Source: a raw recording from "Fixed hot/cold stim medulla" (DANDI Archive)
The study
The authors image live larval zebrafish by two-photon microscopy while the water flowing past them is warmed and cooled, to ask how neurons of the medulla represent hot and cold. Planes through the hindbrain are recorded one after another, each during its own run of the same roughly 18 min temperature sequence.

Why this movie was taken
It is one plane (index 2) of fish 71, 6 days post fertilisation, nac -/-; Elavl3-H2B:GCaMP6s. The field is aimed at the medulla but can include neighbouring regions. The single grey panel shows nuclear GCaMP6s: each small spot is a neuronal nucleus, brighter when its neuron is active. Approximate temperatures: 25 °C at first; 22.4 by 94 s; 25 by 122 s; 29 by 173 s; 32.4 by 236 s; 31 by 336 s; 20.3 by 512 s; 25.7 by 641 s; 30 to 31 from 674 to 745 s; 21 by 949 s; 27 from 1021 s. Each frame averages 15 raw frames (6.3 s), hiding faster changes; 171 frames, 0-1068 s; pixels 0.893 µm. Contrast is fixed; motion and bleaching are uncorrected, orientation may be rotated or mirrored, and the focal plane can drift.

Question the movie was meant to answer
Does the fluorescence of nuclei in this plane change with water temperature, and if so where and when?

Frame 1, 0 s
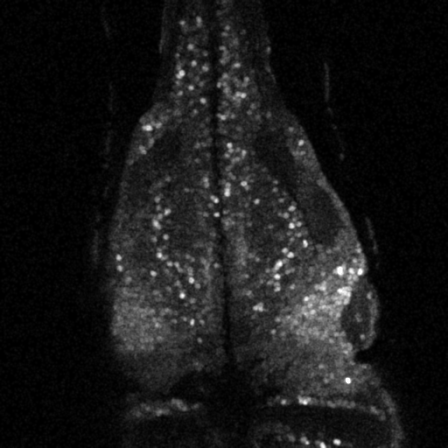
This plane cuts through the hindbrain of a 6-day-old larval zebrafish, where neurons on either side of the midline process sensory input and shape swimming. The tapering end is probably the caudal medulla running toward the spinal cord. The opposite end probably reaches the cerebellum and then the optic tectum, whose cell layers would explain the thin bands of nuclei there. Darker zones between cell groups are likely neuropil, where axons and dendrites meet but few nuclei carry the sensor.

In larval zebrafish, other work shows that trigeminal and other somatosensory neurons detect water temperature and pass signals to the hindbrain, where some neurons follow heating or cooling and others respond to its rate of change. Firing raises calcium, which reaches the nucleus and brightens H2B-GCaMP6s; the nuclear signal decays over seconds. Warming and cooling will test which nuclei do this.

At 25 °C, before any stimulus, bright nuclei are scattered through the caudal medulla and form roughly paired longitudinal columns farther rostrally. A dense lateral population, perhaps cerebellar granule cells, glows more strongly on one side, possibly because the plane is tilted. Brightness here mixes sensor level with resting activity, so this frame is only a baseline; temperature tuning cannot yet be judged.

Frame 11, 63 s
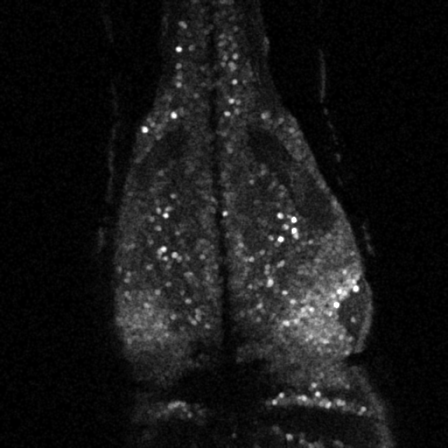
The plane has slipped to a slightly different depth, so most of the change in this interval is a change in which neurons are being sampled rather than in what they are doing. Anatomy that activity cannot alter has shifted: the nucleus-poor gap between hindbrain and tectum has widened, the lateral lobe beside the dense population has narrowed, and the mosaic of nuclei has been replaced. The mosaic is fairly stable to 31 s, then turns over mostly by 50 s across medulla, columns and tectal band alike.

Against this, bright nuclei now cluster in the lateral columns on both sides of the midline, more strongly on one side, and a few stand out in the caudal medulla. Cooling toward 22.4 °C may have begun, so some could be cold-responsive, but they may simply be active cells newly brought into focus. Bleaching would not explain the new bright nuclei. The 0 s frame is therefore a poor cell-by-cell baseline; only nuclei that stay identifiable from here can test temperature tuning.

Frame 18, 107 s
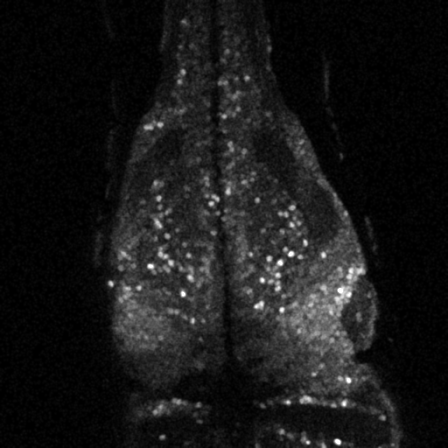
The dense lateral population, possibly cerebellar granule cells, raises its nuclear calcium steadily while the water cools from about 25 to 22.4 °C. On the brighter side it climbs from 69 s to a peak at 88 s, about a quarter above its level before cooling, with intense nuclei along its rostral edge. The dimmer side follows from about 82 s and gains a similar fraction. Both fall from 94 s as the water rewarms, and the brighter side is back at its starting level by 107 s. A bilateral rise that follows cooling and decays over several seconds fits firing reported by nuclear GCaMP6s.

Cold drive is one possible cause. Movement is another: in larval zebrafish, parallel-fibre input from granule cells can increase during spontaneous fictive swimming (PMC5444900), and a struggle could also shift the brain. The sampled plane is moving again: the medial mosaic changes by 88 s and turns over further by 107 s, while the lateral lobe widens. So part of the rise and fall may be cells entering and leaving focus.

The fuller columns of bright medullary nuclei at 107 s are therefore not evidence of temperature tuning. A repeat during later cooling would support a cold response.

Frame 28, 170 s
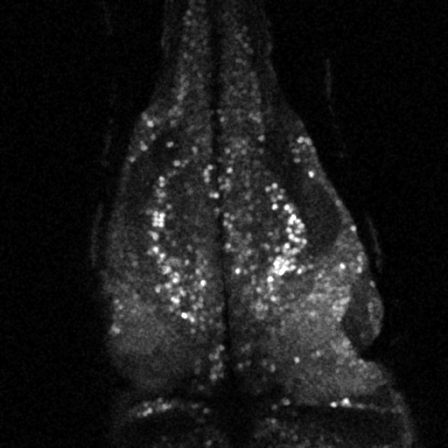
Medullary neurons lining the neuropil on the brighter side give the first sign of a heat response as the water warms from 25 toward 29 °C. One compact ring of nuclei there is recognisable at 119 to 126 s, is lost at 138 s when another depth comes in, and returns at 151 to 157 s. Its brightness is much the same on return, but the water has warmed by less than 2 °C, so this is a weak test.

By 170 s, near 28.5 °C, the ring and the cluster just rostral to it are far brighter, and dense crescents of bright nuclei line the neuropil on both sides. Many of the same nuclei can be picked out at both times, and nuclear GCaMP6s can rise this fast, so heat-driven firing is a good candidate. The brain has also shifted: the lateral lobe has changed shape and new nuclei have appeared near the rostral midline. A different depth therefore adds to the fuller crescents. Following the same ring at steady depth during further heating and later cooling would separate the two.

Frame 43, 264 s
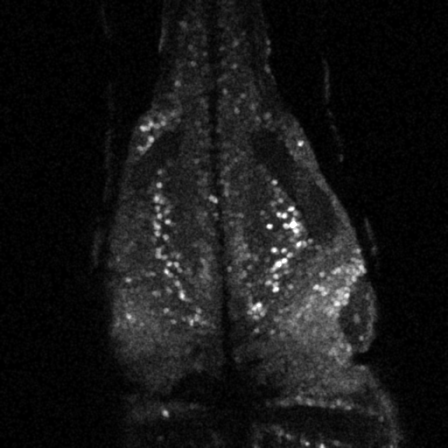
Medullary neurons lining the neuropil on the brighter side stay strongly lit through the whole hot climb, consistent with a heat response that is already near its ceiling at 29 °C. A ring of nuclei and the tight cluster just rostral to it stay recognisable from 170 to 251 s, while the water goes from about 28.5 °C to its 32.4 °C peak. They dim somewhat at 188 to 201 s and are bright again by 232 s, with little further climb. The nuclear layout at 232 s resembles that at 170 s, so the dip could be a small depth shift.

The same ring and cluster were clearly dimmer near 25 °C at 119 to 126 s, so constant sensor expression or tonic firing alone does not explain them. The depth was not identical then, so part of the difference may be focus.

By 264 s another layer is in view. The ring and cluster have given way to sparser nuclei, the midline group has largely gone, and the tectal bands have changed. Bright nuclei beside the lateral lobe, near the possible granule cells, therefore cannot be credited to heat.

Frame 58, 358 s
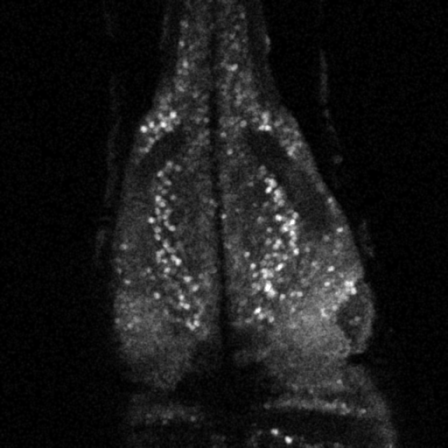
The medullary neurons lining the neuropil hold a largely steady, high state through the warm plateau, so sustained heat neither progressively recruits nor silences this group. The same clusters and the midline pair remain recognisable from 264 to 339 s, near 32 to 31 °C. A few cells come and go: one nucleus just medial to the main cluster is bright at 264 and 314 s but nearly lost at 327 to 339 s, which could be spontaneous firing or a small depth shift.

A compact caudolateral cluster on the dimmer side behaves differently. Its nuclei brighten gradually from 264 s and are strongest at 346 to 352 s, just after the water starts to cool, while nuclei in the caudal medulla also become brighter from about 314 s. Slow recruitment in warm water or a response to the start of cooling could explain this; a slow change of depth could add to it.

The possible granule cells stay near their warm-water level. Only a few nuclei at their caudal margin on the dimmer side brighten at 276 to 295 s, so the population shows no warm response.

At 358 s, with the water already about 2 °C below the plateau, the midline pair is gone, the neuropil has changed shape and the medullary columns fill within one step. This mainly reflects a brief shift to another layer, not an established cooling response.

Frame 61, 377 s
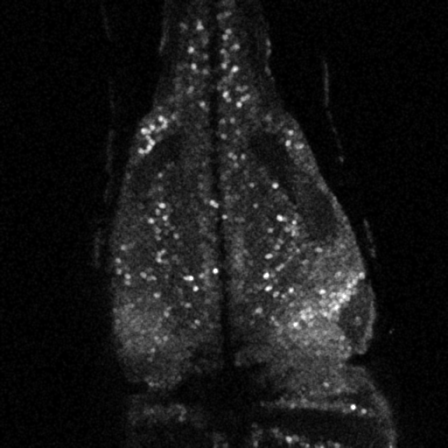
The brain slips back toward a sparser layer of the medulla between 358 and 364 s, which supports reading the full columns at 358 s mainly as a change of depth. A midline pair is visible again and the columns thin on both sides.

From 364 to 377 s the layout is steadier while the water cools from about 28 to 27 °C, so activity can be judged better. Separate nuclei through the caudal medulla brighten further within a recognisable layout, and the caudolateral cluster on the dimmer side reaches a new high. Both fit neurons that respond to the start of cooling, though slight drift could add to them. In the cluster lining the neuropil on the brighter side several nuclei dim, as expected if they were heat-driven, while a few nuclei nearer the midline brighten on the other side.

The possible granule cells begin to rise on both sides, by about 12 to 15% at 377 s compared with the warm plateau, most visibly along their edge beside the lateral lobe. This repeats the association with cooling seen at 88 s; swimming provoked by cooling remains as plausible.

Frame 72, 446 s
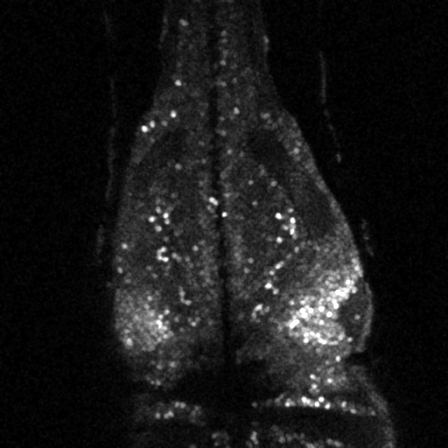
The possible cerebellar granule cells show a strong, sustained rise in nuclear calcium as the water cools from 27 to about 22 °C, their clearest response so far. They climb steadily on both sides, reaching about 20 to 30% above the warm plateau by 402 s and 40 to 45% by 433 to 446 s. Dozens of separate nuclei light up, and the lateral lobe beside them keeps its outline, so refocusing alone is unlikely to explain the rise. It outlasts a single swim bout and repeats the 88 s rise during cooling, which strengthens a cold-linked reading, although repeated swimming could also produce it. The tectal band beside the hindbrain brightens over the same period, so cooling may reach more than the granule cells; slow drift may contribute.

In the medulla, the midline pair and the C-shaped cluster persist without a comparable rise. The caudolateral cluster fades from about 400 s, and nuclei in the caudal medulla fade after 415 s. Two outer nuclei of the caudolateral cluster stay bright while their neighbours dim, so a selective loss of firing in colder water is likely, with drift adding to it.

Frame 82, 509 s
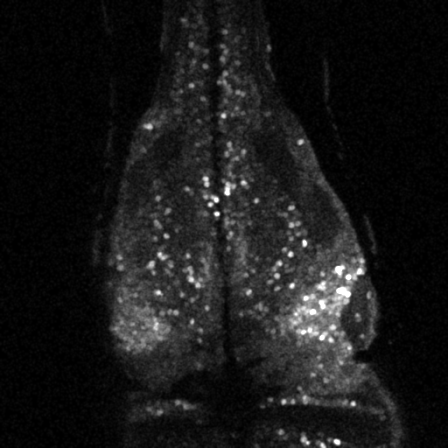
The possible granule cells stay active as the water approaches its coldest point near 20 °C, but their rise stops growing. Cooling has slowed about threefold since 423 s. On the brighter side the signal peaks at 446 to 452 s and eases by about a tenth by 509 s, with intense nuclei still beside the lateral lobe. On the dimmer side fewer nuclei stand out singly after 452 s, yet the population as a whole stays near its raised level. High activity in slowly cooling water suggests that these cells follow low temperature as well as falling temperature. Adaptation, slower cooling or less swimming could each explain the small decline. The medullary mosaic is replaced between 446 and 459 s, so a depth shift probably accounts for part of it.

From 459 to 496 s a diagonal row of medullary nuclei next to the granule cells stays recognisable at nearly constant brightness, showing no graded response to further cooling. Extra nuclei flank the midline at 490 s, largely recede at 496 s and return by 509 s. The layout shifts with them, which favours small depth changes over cold recruitment.

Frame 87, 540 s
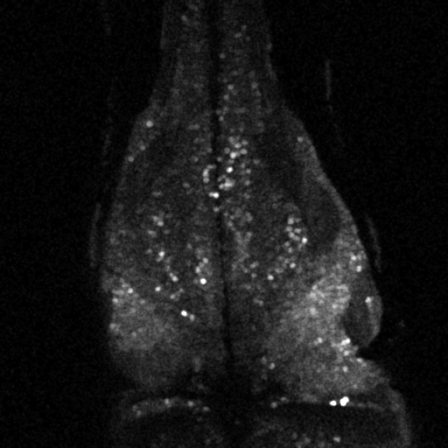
The possible granule cells lose calcium as soon as cooling ends near 20 °C and rewarming begins at about 512 s. From 509 to 521 s the sampled layer holds: the intense nuclei beside the lateral lobe remain recognisable while the granule-cell population around them dims by about a tenth. The diagonal row of medullary nuclei stays bright, so neither bleaching nor a general loss of signal explains the fade. The water is still near 21 °C, so cold alone does not keep these cells active; the turn to warming itself may switch them down. Adaptation or fewer swims could produce the same decline.

By 528 s a deeper or shallower layer has slipped in. The row gives way to a compact cluster lining the neuropil, the midline group is rearranged, and a very bright tectal pair appears, so these are not newly recruited by rewarming. The neuropil-lining cluster is the one that shone in the first hot period; in this 22 to 23 °C water its nuclei are recognisable but much dimmer, which supports a heat response. The granule cells keep fading toward a diffuse glow to 540 s, probably as nuclear calcium clears.

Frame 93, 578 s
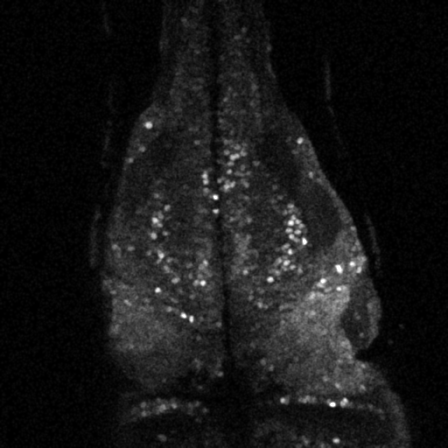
The possible granule cells finish quieting as the water rewarms from about 22.6 °C at 540 s to 24.5 °C by 564 s. The intense nuclei at their rostral edge beside the lateral lobe fade from 540 to 559 s, and the population is back at its warm-water level by about 550 s. Over the same period, the medullary cluster and the midline arc of nuclei stay recognisable, so nuclear calcium is probably clearing as firing drops. Both the end of cold and the change to warming could cause this, and less swimming would look the same. A few granule-cell nuclei farther caudally brighten at 565 s, before the layout changes much, suggesting sparse renewed firing rather than a population response.

At 572 s the sampled depth changes slightly: the medullary columns fill on both sides, the midline arc rearranges by 578 s, and the tectal band gains cells. The neuropil-lining ring also brightens with the water near 24.6 °C, but because the depth changed at the same step this cannot be called a warming response. The bright pair beside the granule cells on the dimmer side fades by 559 s and returns at 572 s, which also fits movement out of and back into focus. The intense nuclei at the granule cells' caudal border at 578 s remain ambiguous.

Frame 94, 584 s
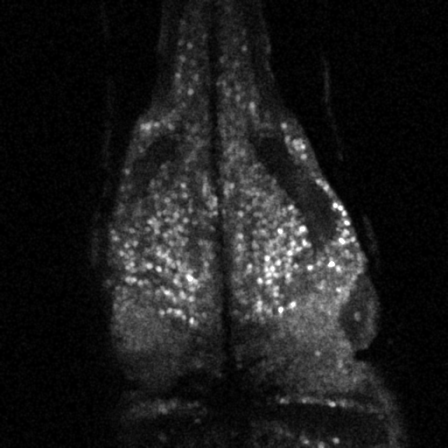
A large part of the rostral medulla raises its nuclear calcium within one 6.3 s step, the start of a broad burst of activity on both sides. Densely packed nuclei light up on either side of the midline, and the mean brightness of the medulla beside the neuropil nearly doubles. The event is regional: the possible granule cells keep a diffuse glow, and the tectal band and lateral lobe change only modestly. The water is warming very slowly, so a sudden thermal response is unlikely; a struggle or arousal event is more plausible, though no movement can be seen.

The brain also shifts a little, since the compact cluster, the midline arc and the very bright tectal nuclei seen at 578 s are lost or rearranged. That shift is too small to explain a medulla full of new bright nuclei. The neuropil on the brighter side looks like a long, sharply bounded strip, with bright nuclei along its outer rim, partly because the neurons bordering it are now lit and partly because of the shift. The intense nuclei at the granule cells' caudal border at 578 s have mostly given way to a different pattern, so they cannot be assigned a warming response.

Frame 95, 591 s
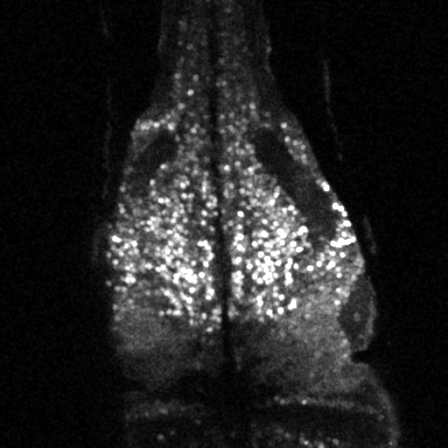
Neurons through much of the rostral medulla raise their calcium together here, the broadest brightening so far. The rise that began at 584 s grows by about another 40%, and nuclei shine on both sides, including columns lining the midline that were faint one step earlier. The anatomy mostly holds: the long neuropil strip on the brighter side, the nuclei along its outer rim and the lateral lobe keep their shape, and many of the same nuclei were already lit at 584 s. A new layer is therefore unlikely to explain the increase. The neuropil on the dimmer side stands out as a better-defined oval, as expected when the neurons around it light up, although slight refocusing may help.

The water is only slowly rewarming, which makes a sudden thermal response less likely than a struggle or arousal event, with slow nuclear calcium peaking after it. The possible granule cells keep their diffuse glow and the tectal band shows no matching surge, so the event belongs mainly to the medulla. A decay of the same nuclei at this depth would confirm activity.

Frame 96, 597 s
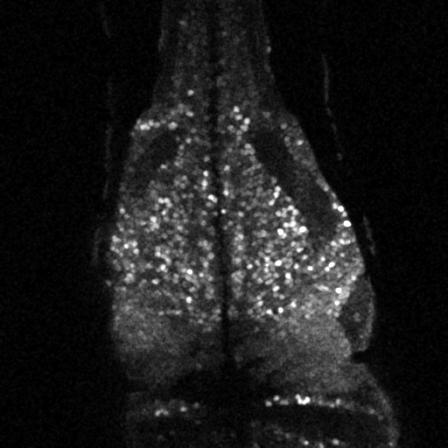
Much of the rostral medulla loses its raised calcium within one 6.3 s step, as expected if the 591 s brightening was a transient burst of activity. The nuclei dim on both sides, yet almost all stay resolved in the same places, and the columns beside the midline hold their position. The long neuropil strip, the opposite oval and the lateral lobe keep their shape, so a large depth jump is unlikely. The pace is not too fast for the sensor: H2B-GCaMP6s signals decay with a time of about 3.5 to 4.1 s in other larval recordings (PMC8154985), so losing a third or more of the signal in one step is plausible.

The dimming is uneven. Some nuclei along the inner edge of the neuropil strip remain bright, while a small group near its caudal end, a few beside the midline and the tectal band on both sides become brighter. These could be later-firing neurons or cells moving into focus. The possible granule cells keep their diffuse glow. Slow rewarming does not readily explain so brief a rise and fall; a struggle or arousal event remains more plausible, though no movement is visible.

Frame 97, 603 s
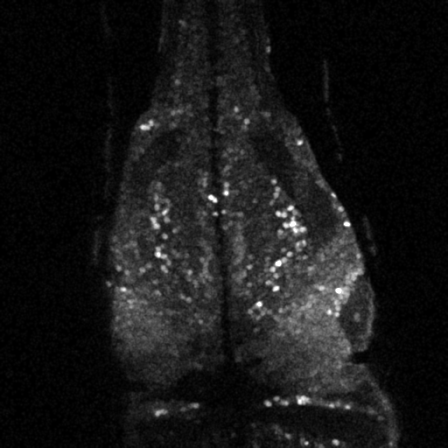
The medullary burst is nearly over: nuclear calcium has fallen again within one step, leaving the sparse, persistently bright neurons standing out. The compact cluster, diagonal row and paired midline nuclei are clear again, and most of the other nuclei that shone at 591 s remain as faint spots in the same places. The strip's caudal part and the opposite oval lose their sharp borders because the neurons around them have dimmed. The lateral lobe, tectal band, midline pair and much of the cluster match 597 s closely, so the tissue has hardly moved while the medulla darkens. A simple displacement that relaxed would have changed those structures too.

The event therefore rose over about 10 s and decayed over the next 10 to 15 s, as a short burst of firing seen through nuclear GCaMP6s would. A small depth change remains likely overall, because the layer now in view differs from that at 578 s. The burst came while the water was near 25 °C and changing slowly, so a struggle or arousal event fits better than a warming response; no movement record is available to decide.

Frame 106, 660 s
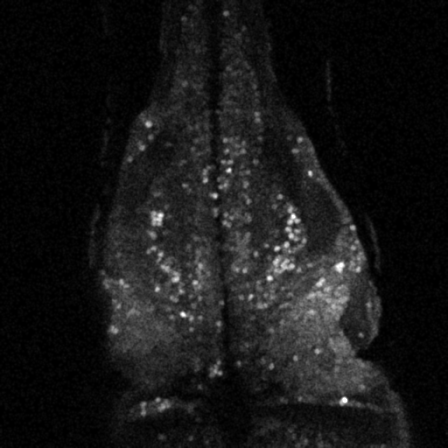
While one layer holds steady from 603 to 628 s, a few possible granule cells fire more strongly as the water slowly rewarms. Beside the lateral lobe, one bright nucleus is joined by several neighbours at 616 s; two or three stay bright to 628 s and weaken by 641 s. A short string of nuclei near the tectal border appears at 616 s, blurs at 622 s and is gone by 628 s. The diagonal row and the small group rostral to it barely move, so local calcium transients are likely, though a slight tilt could add the string. The wider population keeps its diffuse glow, so this is not a repeat of the cooling-phase burst.

The medullary cluster and row dim modestly by 628 s, which slow drift or fading after the burst could explain.

By 653 s another depth has replaced the mosaic: the row merges into a crescent, midline nuclei appear caudally, and the tectal band changes. This brings back the ring and cluster that line the neuropil. With the water warming faster, near 28 °C at 660 s, the cluster is clearly brighter than it was at 22 to 23 °C around 540 s. Heat-driven firing is a good candidate, although the return of the layer itself fills much of the medulla.

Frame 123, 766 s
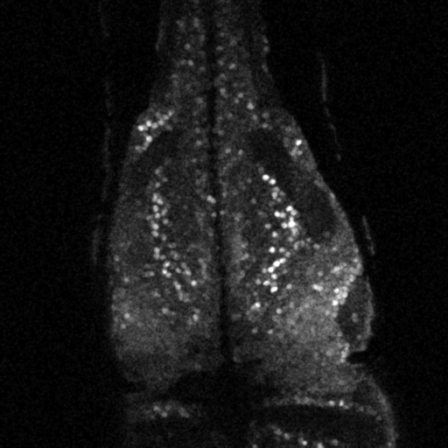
Neurons lining the medullary neuropil on the brighter side are bright again in the second hot period, repeating the first. Their ring and the adjoining cluster stay recognisable from 678 to 729 s, near 30 to 31 °C, well above their brightness in the 22 to 23 °C water around 540 s, and with no lasting trend while the heat is held. Medullary columns on both sides brighten at 716 s and largely fade by 729 s, around a preserved ring and midline group. This could be brief shared activity, but the extra nuclei suggest some refocusing, and the constant heat does not explain the reversal.

A few other cells remain candidates. Several possible granule cells near the lateral lobe strengthen by 697 s, as do two medullary neurons just rostral to the ring. Heat drive, spontaneous firing or slight tilt could each account for them. The granule-cell population as a whole stays at its low warm-water level.

By 748 s another layer has replaced the ring and caudal midline nuclei. Cooling has just begun, and the caudolateral cluster on the dimmer side becomes brighter from 741 to 766 s, as it did around the start of the first long cooling. Part of this is the cluster coming into the plane.

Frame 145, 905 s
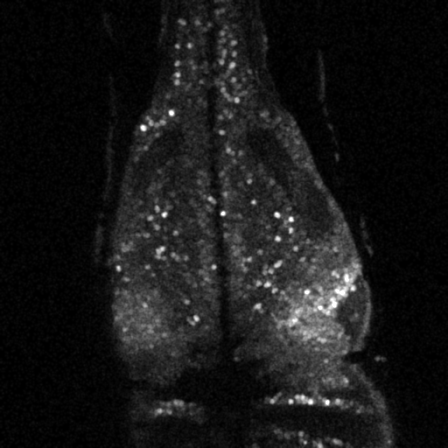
The possible granule cells respond to cooling again, this time at a nearly steady depth. Through 880 s, in water still above 25 °C, they keep a mostly diffuse glow with modest strengthening along the lateral lobe. They rise from about 886 s as cooling resumes, and by 905 s many nuclei there and farther medially are intense. The lateral lobe's outline, the midline pair and the nearby medullary nuclei stay recognisable from 861 s, so raised nuclear calcium is more likely than refocusing. Both sides have gained a similar fraction, about a sixth, though the side that was already brighter looks more striking. The cells stayed quiet through the early descent from 30 to 26 °C, so falling temperature alone is insufficient; they may need cooling into a particular range, or be driven by swimming that cooling provokes.

The early descent instead belongs to other neurons. Nuclei in the caudal medulla and the caudolateral cluster on the dimmer side are brightest from about 773 to 836 s, then fade, repeating their behaviour in the first long cooling. Two outer nuclei of the cluster stay bright while the rest dim, so a real loss of activity is likely. The mosaic shifts before 836 s, so drift also contributes. Some tectal nuclei brighten too, with the same ambiguity.

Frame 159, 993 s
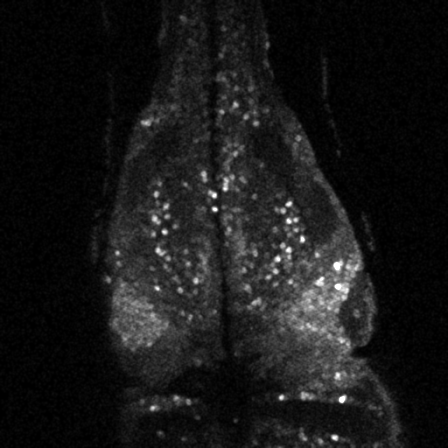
The possible granule cells sustain their rise through the coldest part of this cycle, near 21 °C, then quiet as the water begins to rewarm. On the brighter side, activity spreads from the edge of the lateral lobe into dozens of nuclei by 917 s, eases slightly around 936 s, and stays high from 949 to 974 s although the temperature is then almost constant. Steady cold can therefore hold these cells active for at least 25 s. The dimmer side rises with it, with separate nuclei brightening by 930 s. By 980 s many intense nuclei on the brighter side have faded while the lobe, midline pair and main medullary clusters remain recognisable, so falling calcium is likely; most of the rise is gone by 993 s, when the water is only about 0.5 °C warmer. This third cooling-linked episode strengthens a thermal association, although cold-evoked swimming could still drive it.

Nuclei in the caudal medulla flash for about one step at 942 and again at 974 s while the surrounding anatomy largely holds, as brief motor activity might produce. Medullary nuclei lining the neuropil look fuller at 917 and 949 s but recede between, which favours slight refocusing. By 993 s a different layer is in view, so neither the replaced medullary nuclei nor the dimmer side's denser glow shows a warming response.

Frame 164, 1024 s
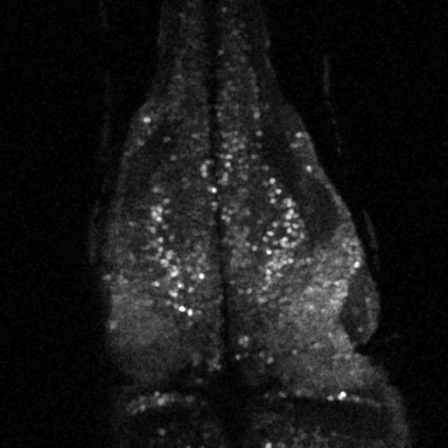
The possible granule cells settle to a diffuse glow as the water rewarms toward 27 °C, completing the quieting that began around 980 s. A new layer enters at 999 s, so the first drop is partly a change of cells. From 999 to 1011 s, however, the medullary ring and the midline C-shaped group hold their layout while separate granule-cell nuclei on the dimmer side fade. The intense nuclei near the lateral lobe also vanish between 1005 and 1011 s. Falling calcium is likely, though slight tilt may contribute. All three cooling-linked episodes have now ended in quiet once rewarming began, but reduced swimming remains an alternative.

The medullary ring is dim in the 23 to 26 °C water through 1018 s, much as it was around 540 s. At 1024 s, with the water just reaching 27 °C, the ring brightens and medullary crescents fill on both sides within one step. The midline group persists, and renewed heat drive fits what this ring did before. The reshaped neuropil edge and new tectal nuclei show that a partial depth shift also contributes, so one step cannot separate the two.

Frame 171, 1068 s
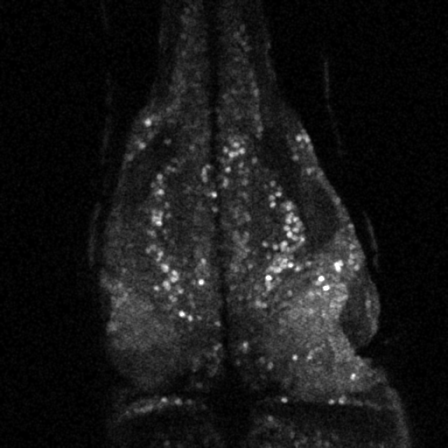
Medullary neurons lining the neuropil end the run at an intermediate brightness in water near 27 °C. Their crescents thin on both sides by 1030 to 1037 s, fill by 1043 s, thin again by 1062 s and refill by 1068 s. A core cluster on the brighter side and the midline group stay recognisable throughout, while the cells around them change. These reversals have no matching thermal change, so small depth shifts or shared spontaneous activity cause them. Averaged over them, the core cluster is brighter than at 22 to 24 °C and dimmer than in the 29 to 32 °C periods.

The possible granule cells keep their diffuse glow. A few intense nuclei near the lateral lobe stand out at 1055 s, weaken at 1062 s and return at 1068 s with the fuller crescents, so refocusing is as likely as sparse firing.

Over the whole run, the granule-like cells give the clearest thermal response, rising in each cooling, though swimming could also explain it. The neuropil-lining ring and cluster are the best candidates for heat activation, and the caudolateral and caudal medullary groups for a response early in cooling. Depth shifts limit confidence in all the medullary cases.

